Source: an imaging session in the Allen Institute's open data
# After the picture has gone: a second, speed-dependent code in the upper layers of mouse visual cortex

In this patch of primary visual cortex, the busiest neurons include a dozen that fire when there is nothing to see. They wait until a preferred picture has left the screen, then respond a tenth to a third of a second later, against plain grey. These cells make up 13% of the recorded neurons and produce 44% of the calcium events. Between them they identify the vanished picture as well as the other cells identified it while it was there.

This looks like a short memory, but is more probably a visual after-response. It uses largely different cells from those that saw the picture. It has mostly faded by the time the next picture arrives. And it depends on where the eye points and how fast the mouse runs: when the animal stops, the group still fires but says little about the picture.

## The circuit and the experiment

Excitatory neurons in layer 2/3 of primary visual cortex combine visual input from layer 4 with input from neighbours, from other cortical areas and from systems that signal movement and arousal. They fire sparsely, under strong local inhibition, and pass their output to higher visual areas.

Here 91 of these neurons were imaged 175 µm below the surface in a four-month-old female mouse. They carried the calcium indicator GCaMP6f, which brightens when a cell fires, so wholly silent cells are easily missed. Response sizes below are percentage rises in that fluorescence, and a calcium event is one detectable jump, probably a short burst of spikes.

The mouse had been trained to lick for water when a repeating picture changed, and knew the eight pictures from 19 earlier sessions. This was its first passive session, with the spout withdrawn. For an hour, pictures appeared for 250 ms, separated by 500 ms of grey. The picture changed 358 times, and 189 flashes were left out. Five minutes of blank screen came before and after, followed by ten showings of a 30-second film.

Passive did not mean idle. The mouse ran during 95% of the flash cycles, at a median of 39 cm/s, and covered about 1.3 km in the hour. All measurements below come from this one animal on this one day.

## 1. Each responsive cell has a picture and a moment

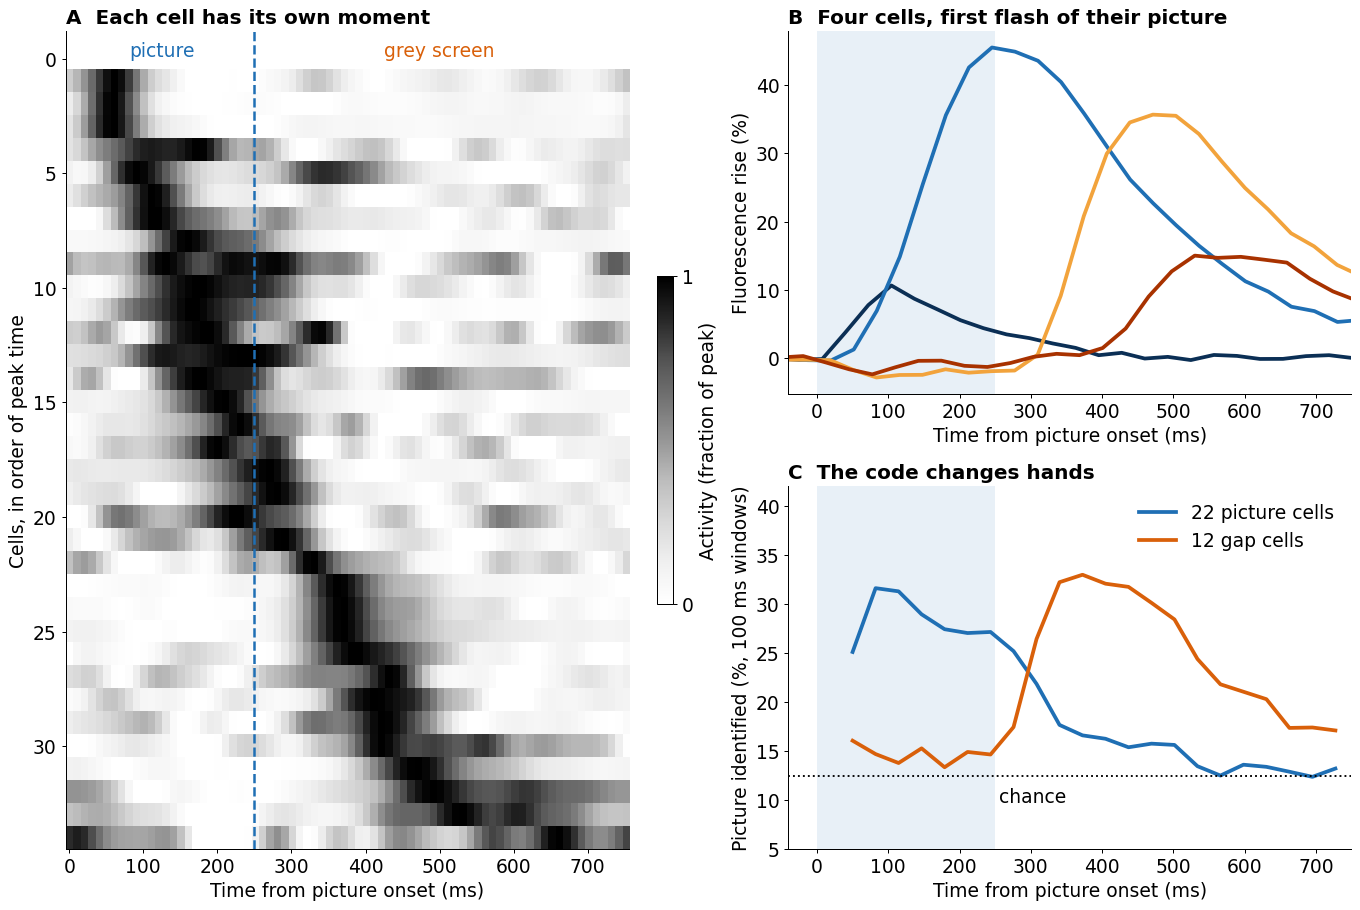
*A: activity of the 34 driven cells for their best picture, with the indicator's slow decay removed. The order comes from half the trials and the display from the other half. B: two picture cells (blues) and two gap cells (orange, red). C: how well each group identifies the picture. Blue shading marks the picture in all figures.*

Most neurons were quiet, and the median cell produced one calcium event every two minutes. Thirty-four cells (37%) were clearly driven, meaning that some picture gave a repeatable response of at least 2.5%. Their median response was 5% and the largest was 38%. They were selective: in 20 of them only one of the eight pictures reached half the best response.

Their timing spanned most of the cycle. The three earliest peaked about 60 ms after picture onset. In all, 22 cells peaked during the picture or within 70 ms of its end, close enough to be explained by visual delay. I call these picture cells. The other 12 peaked 360 to 590 ms after onset, which is 110 to 340 ms after the screen had returned to grey. I call these gap cells. The two names divide what may be a continuum.

Each cell kept its appointment. Peak times from separate halves of the trials differed by a median of 10 ms (correlation 0.98). The gap responses were not the lingering glow of earlier spikes, because fluorescence was flat or falling during the picture and rose only afterwards. Gap cells were as selective as picture cells: in both groups the second-best picture gave about a third of the best response. Five of the eight pictures had gap cells of their own.

Earlier work with this task noted that excitatory cells respond to one or a few pictures, sometimes after offset (Garrett and colleagues, eLife 2020, PMC7043888). What stands out here is the gap cells' share of all events: 44%, including 12% from a single cell, against 36% for picture cells.

The likeliest explanation for the earlier gap cells is an off response. When a picture gives way to grey, its dark regions brighten and its bright regions darken, which is a new stimulus specific to that picture. Several gap cells peaked about 110 ms after offset, much as some picture cells did after onset. The latest ones seem too slow for this alone. My guess is that they rebound from inhibition or follow a slowly fading afterimage.

## 2. The picture's identity changes hands

A simple linear readout of the 91 cells named the picture on 44% of single flashes it had not been trained on, using activity 50 to 300 ms after onset. Chance is 12.5%. Using activity from 350 to 600 ms, with the screen grey, it again scored 44%.

The two codes had almost nothing in common. A readout trained during the picture scored 15% in the gap, and one trained in the gap scored 12% during the picture. Picture cells alone fell from 43% to 19% between the two periods, while gap cells alone rose from 17% to 42%. A downstream neuron could therefore tell "this picture is here" from "this picture has just gone" by which inputs were active.

The gap code rested on few cells, and without three of the strongest it fell to 29%. It was not simply an echo of behaviour. Running, pupil, gaze and brain movement together did carry some information about the picture (21%), but the gap code still scored 42% once speed, pupil and gaze were discounted.

Two observations argue against a learned prediction of the next flash. Gap cells responded to the first flash of a new picture with 95% of their later strength, taken as a group. And when a flash was omitted, the nine earlier gap cells produced just 1% of their usual response: they need a real picture to end. The three latest instead kept firing into the omission, two of them steadily until the next picture arrived.

The signal is a poor bridge between pictures. In the last 100 ms before the next flash, the whole population's score was down to 15%. A faint trace, around 20% over longer windows, did survive to the end of an omission, more than a second after the last picture. Similar fading traces occur in the visual cortex of anaesthetised cats (Nikolić and colleagues, PLoS Biology 2009, PMC2785877), so they need neither training nor attention. Whether this mouse uses its trace during the task is unknown.

## 3. Gap responses depend on running speed and gaze

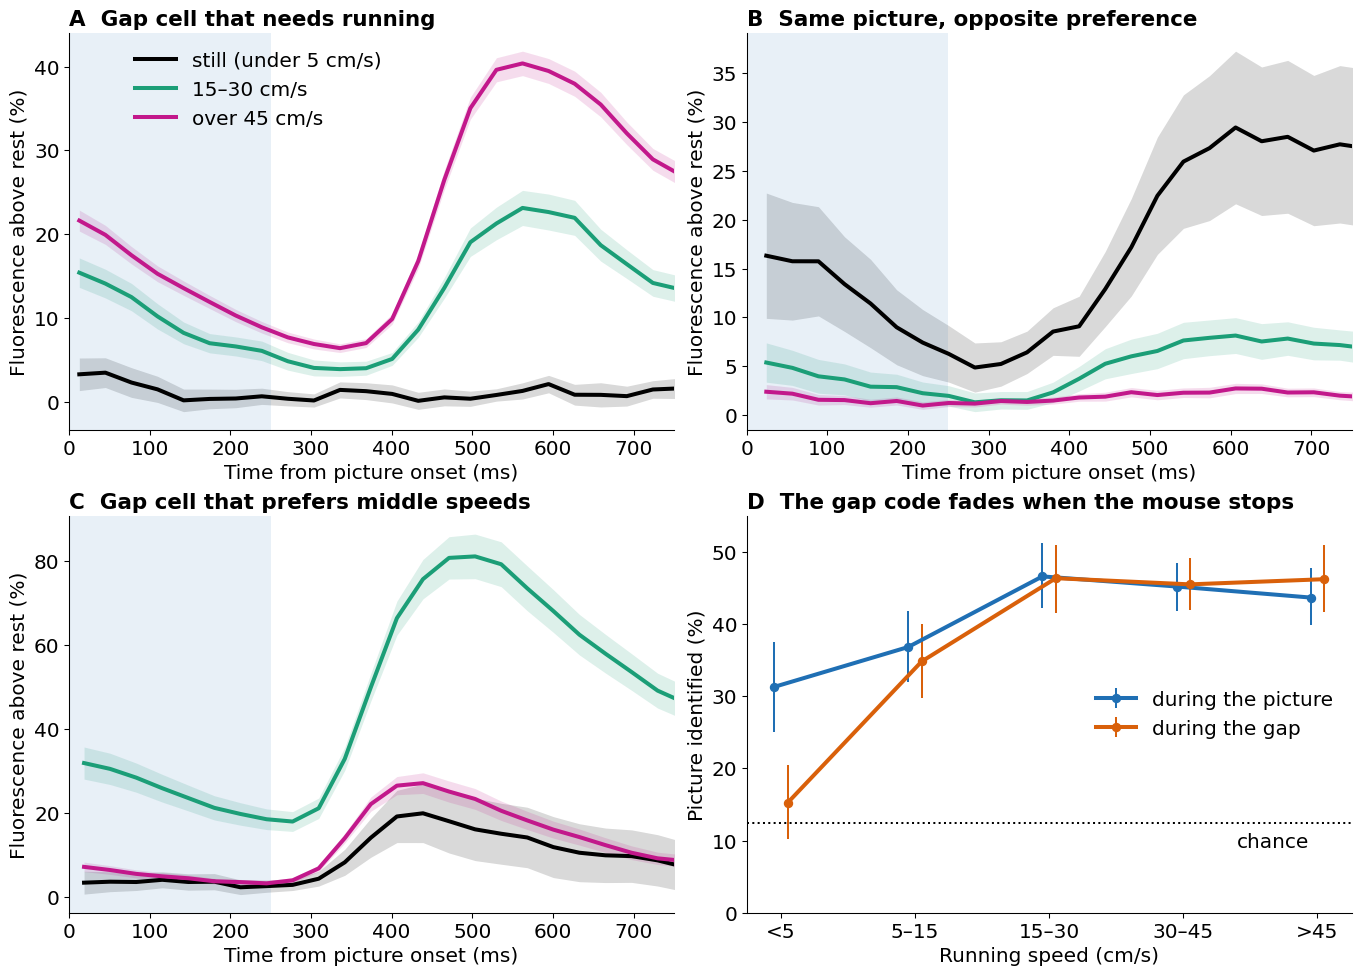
*A to C: three gap cells at three running speeds. The raised level at time zero is left over from the previous cycle. D: identification of the picture at each speed, with 95% intervals.*

Running did not act as a single volume control. One gap cell reached 40% after its picture when the mouse ran faster than 45 cm/s, 23% at 15 to 30 cm/s, and 2% when it stood still. A second gap cell preferred the same picture and did the reverse, reaching 29% at rest and 3% at top speed. The strongest cell in the field preferred a middle pace: 20% at rest, 81% at 15 to 30 cm/s and 27% at top speed. On the long blank screen, all three were nearly silent despite running.

Speed shaped the responses of 6 of the 12 gap cells, beyond what pupil size, gaze, brain movement and time in the session could explain. Two preferred fast running, two middle speeds and two slow movement or rest. Four of the 22 picture cells were also affected, so the groups may not differ. In three strongly responding gap cells, speed alone predicted 17 to 22% of the flash-to-flash variation, and pupil size, the usual index of arousal, only a few percent.

Gaze mattered at least as much. Eye position predicted 13 to 50% of the variation in five gap cells, and up to 38% in picture cells. One late gap cell reached 46% with the eye turned one way and 3% with it turned the other. This suggests a visual origin, since moving the eye changes which part of the picture a cell sees.

Above 15 cm/s, the population identified the picture equally well during the flash (45%) and in the gap (46%). On the 230 flashes when the mouse was still, the picture code weakened to 31%, but the gap code dropped to 15%, close to chance. Neither gaze nor time in the session explained the drop, and a readout trained only on slow periods did little to repair it. Yet the gap cells produced as many events at rest as during running, about 0.6 per gap between them. At rest, one cell supplied 40% of these, and only 30% followed a cell's best picture, against 70% at top speed.

Rising, falling and peaked speed tuning are all known in this layer (Christensen and Pillow, Nature Communications 2022, PMC8967903). Running also recruits several classes of inhibitory neuron during visual stimulation (Pakan and colleagues, eLife 2016, PMC5030095). A plausible mechanism, untested here, is that excitation and inhibition grow with speed at different rates in each cell, so that a weak visual after-signal crosses threshold only within one range of speeds.

## 4. Repetition weakens some cells and strengthens others

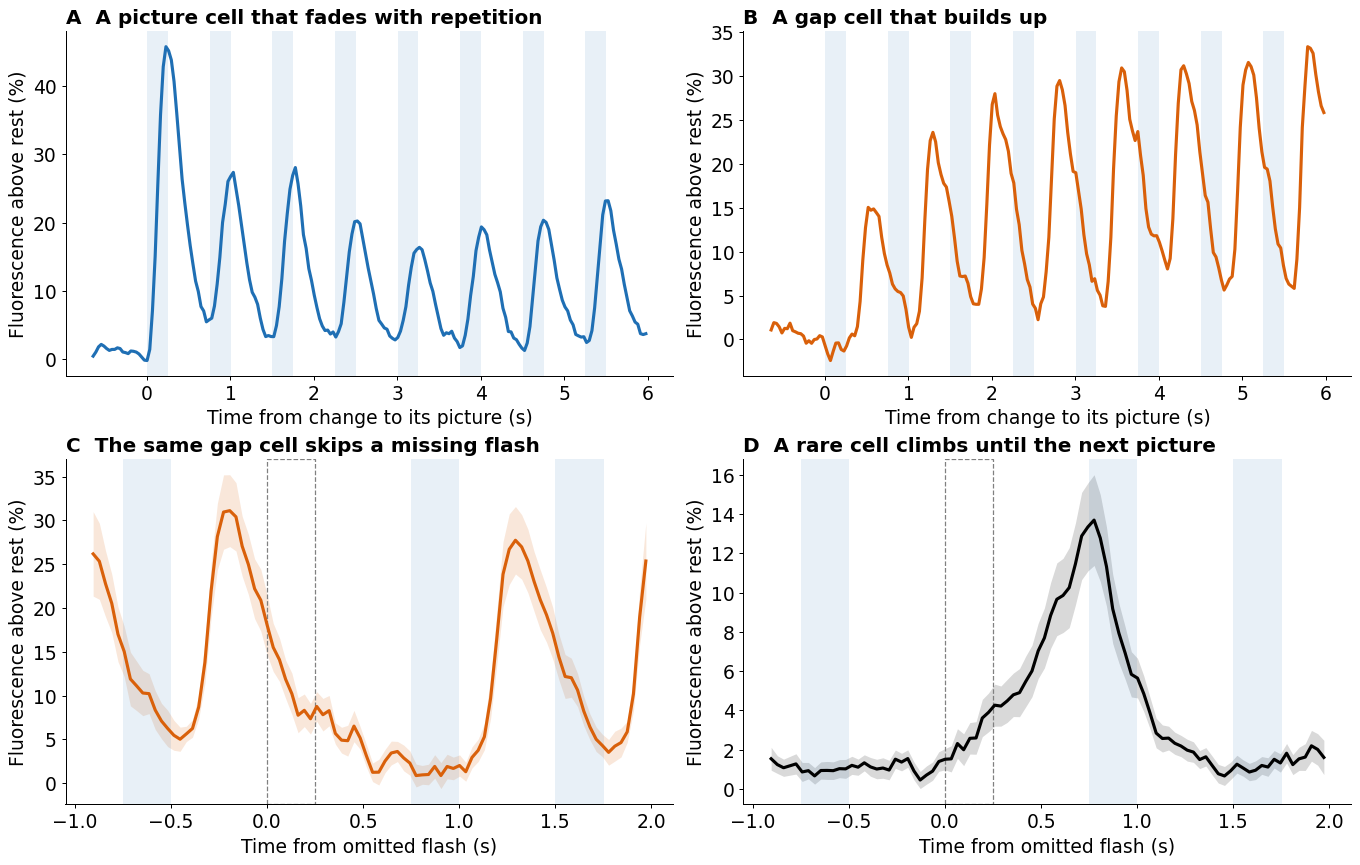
*A and B: two cells after a change to their preferred picture. C and D: responses around an omitted flash, marked by the dashed box.*

A changed picture evoked twice the population response of a repeated one. The average hides opposite behaviours.

Four driven cells faded significantly, with a first response 1.6 to 5 times their response on the fifth to tenth flashes. Five grew significantly. In four of these the first response was only 33 to 56% of the later level, which they approached over about four flashes, or three seconds. The fifth did not respond to the first flash at all. The other 25, many of them weak, showed no clear change.

A cell's tendency was consistent between separate halves of the trials (rank correlation 0.66), and it held when only fast running was considered. It did not follow timing. The growing cells included two of the very earliest picture cells as well as three late gap cells.

A pause tended to undo both effects. After an omitted flash, the fading cell in the figure doubled its response, whereas one of the early growing cells lost nearly half. Across cells, the effect of a pause resembled the effect of a change (rank correlation 0.57). This suggests a process that partly relaxes within a second or so.

Other work finds both depressing and sensitising neurons in mouse visual cortex, and attributes the difference to their balance of input from parvalbumin and somatostatin interneurons (Heintz and colleagues, Nature Communications 2022, PMC8873261). By analogy, the fading cells here may be gaining inhibition while the growing cells lose it.

The mouse itself noticed the changes at first. In the opening ten minutes it slowed by 4.4 cm/s just after a change. After twenty minutes that reaction could no longer be detected. The cortex preferred changes twofold in fluorescence in both periods, although in events the ratio fell from 2.7 to 1.8. The preference therefore seems to need neither reward nor a visible reaction.

## 5. A few cells are held down by the pictures

Three cells were 5 to 22 times more active on the long blank screens than during the hour of flashes. The difference appeared both before and after that hour, so slow drift cannot account for it. Two of the three had a preferred picture, but even that left them no more active overall than the blank screen did. Their favourite may simply be the picture that suppresses them least. Three is a lower limit, since calcium cannot show inhibition in a cell that is already silent.

Three of the 91 cells increased their activity when a flash was omitted, close to the 2.3% reported for excitatory cells viewing familiar pictures (Garrett and colleagues). Two were the late gap cells that fired throughout omissions. The third and clearest produced an event on 24% of omissions, against 3% of ordinary cycles. Its signal climbed smoothly for three quarters of a second and turned down as soon as the next picture arrived.

Electrical recordings in this task likewise find ramps through omissions in visual cortex (Science Advances 2025, PMC12094227). The simplest reading is that each picture imposes inhibition, which wears off as the grey continues. That fits one of the two gap cells, which was also among the three that preferred the blank screen. It fits the clearest cell less well, because that cell was only half as active on the blank screen as during the flashes. Its ramp seems to require recent pictures, so either a slow rebound or a timing signal remains possible.

## 6. The cells form a sequence in time, with no sign of a chain

The orderly progression of peaks invites the idea that each cell triggers the next. If a picture cell strongly drove a gap cell, an unusually large response in the first should be followed by a large one in the second. Across 26 such pairs sharing a preferred picture, the average correlation was only 0.01.

Shared variability was weak throughout. The average across all pairs was also 0.01, and the strongest common pattern held 2.2% of the variance, against 1.4% for independent cells. Cells with the same preferred picture, or from the same timing group, lay no closer together than chance. Imaging noise and the removal of background fluorescence both lower these correlations, and lighter removal gave an average of 0.04.

Where two cells did vary together, a common influence was often responsible. One pair with a shared picture fell from 0.31 to 0.07 once behaviour and elapsed time were accounted for. The two gap cells with opposite speed preferences went from −0.21 to −0.05. The sequence may reflect separate inputs with different delays, although weak links or a chain through unrecorded neurons would go unseen.

## 7. A film wakes cells that ignored the pictures

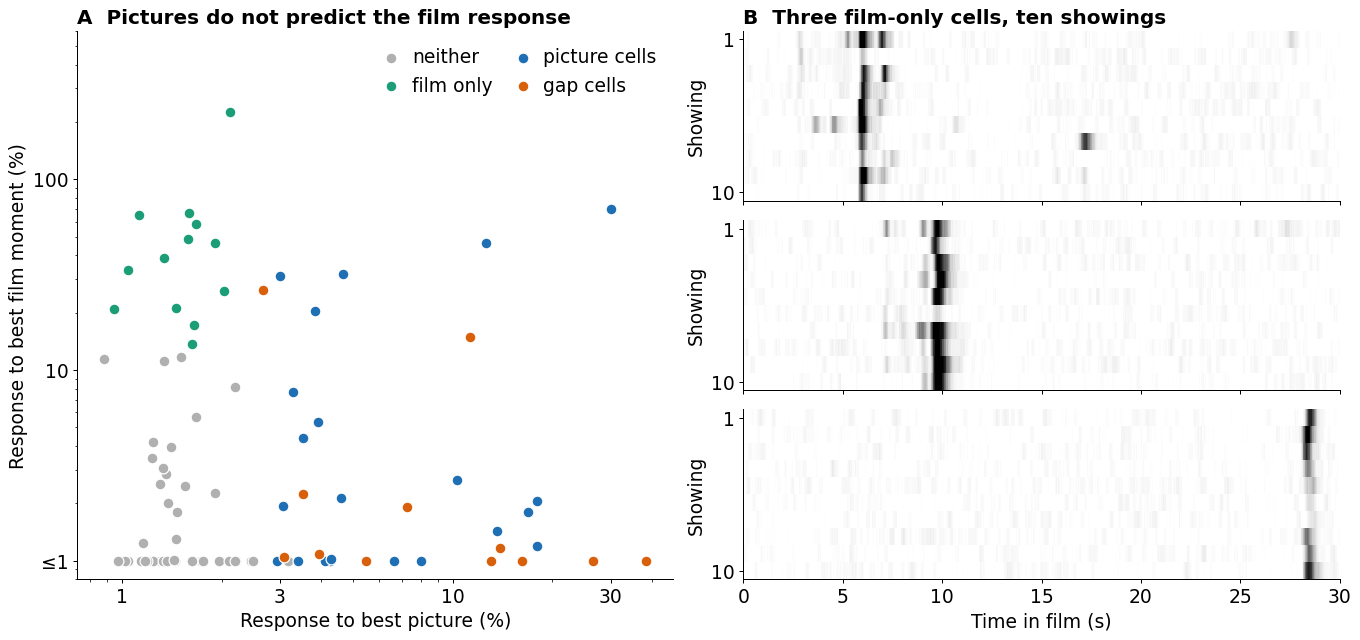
*A: each cell's response to its best picture and to its best moment in the film. B: three cells that the pictures did not drive, with darker marks for stronger activity.*

Twenty cells responded reliably to the film, with peaks above 10%. Thirteen of them had not been driven by any picture. Those 13 produced 0.3 events per minute during the flashes and 0.4 on the blank screen just before the film, then 5.2 during it. Their median response was 39% at their best film moment, against under 2% for their best picture. A typical film cell was active for only 0.6 seconds of the 30, at the same point on successive showings.

Picture responses did not predict film responses. Seven cells responded to both, where chance would give 7.5, and response sizes were uncorrelated (0.01). The gap cells went the other way, falling from 4.3 to 1.5 events per minute, as might be expected when the screen no longer cuts to grey.

The silence of many cells during the pictures probably reflects narrow selectivity, since the film offers motion and far more patterns than eight still images. But long familiarity may have weakened the picture responses, and during the film the pupil was wider and the mouse tended to change pace at the same scenes. Forty-four cells, nearly half, were not clearly driven by either stimulus.

## How far this goes

The gap code is well supported within this session. Faint stray light from the monitor confirmed stimulus timing to within one imaging frame, and the late rises were present with or without correction for the surrounding tissue's fluorescence. The code was present in every third of the hour, at 40 to 48%. Individual cells were less steady: ten of the 34 weakened over the hour and five strengthened, in part perhaps because the focal plane drifted.

Its generality is open. It rests on twelve cells in a mouse that hardly stopped running, and the stops were brief interruptions, unlike settled rest. What these neurons report after a picture ends depends on which picture it was, how many times it has just been shown, where the eye points and how fast the mouse is moving.

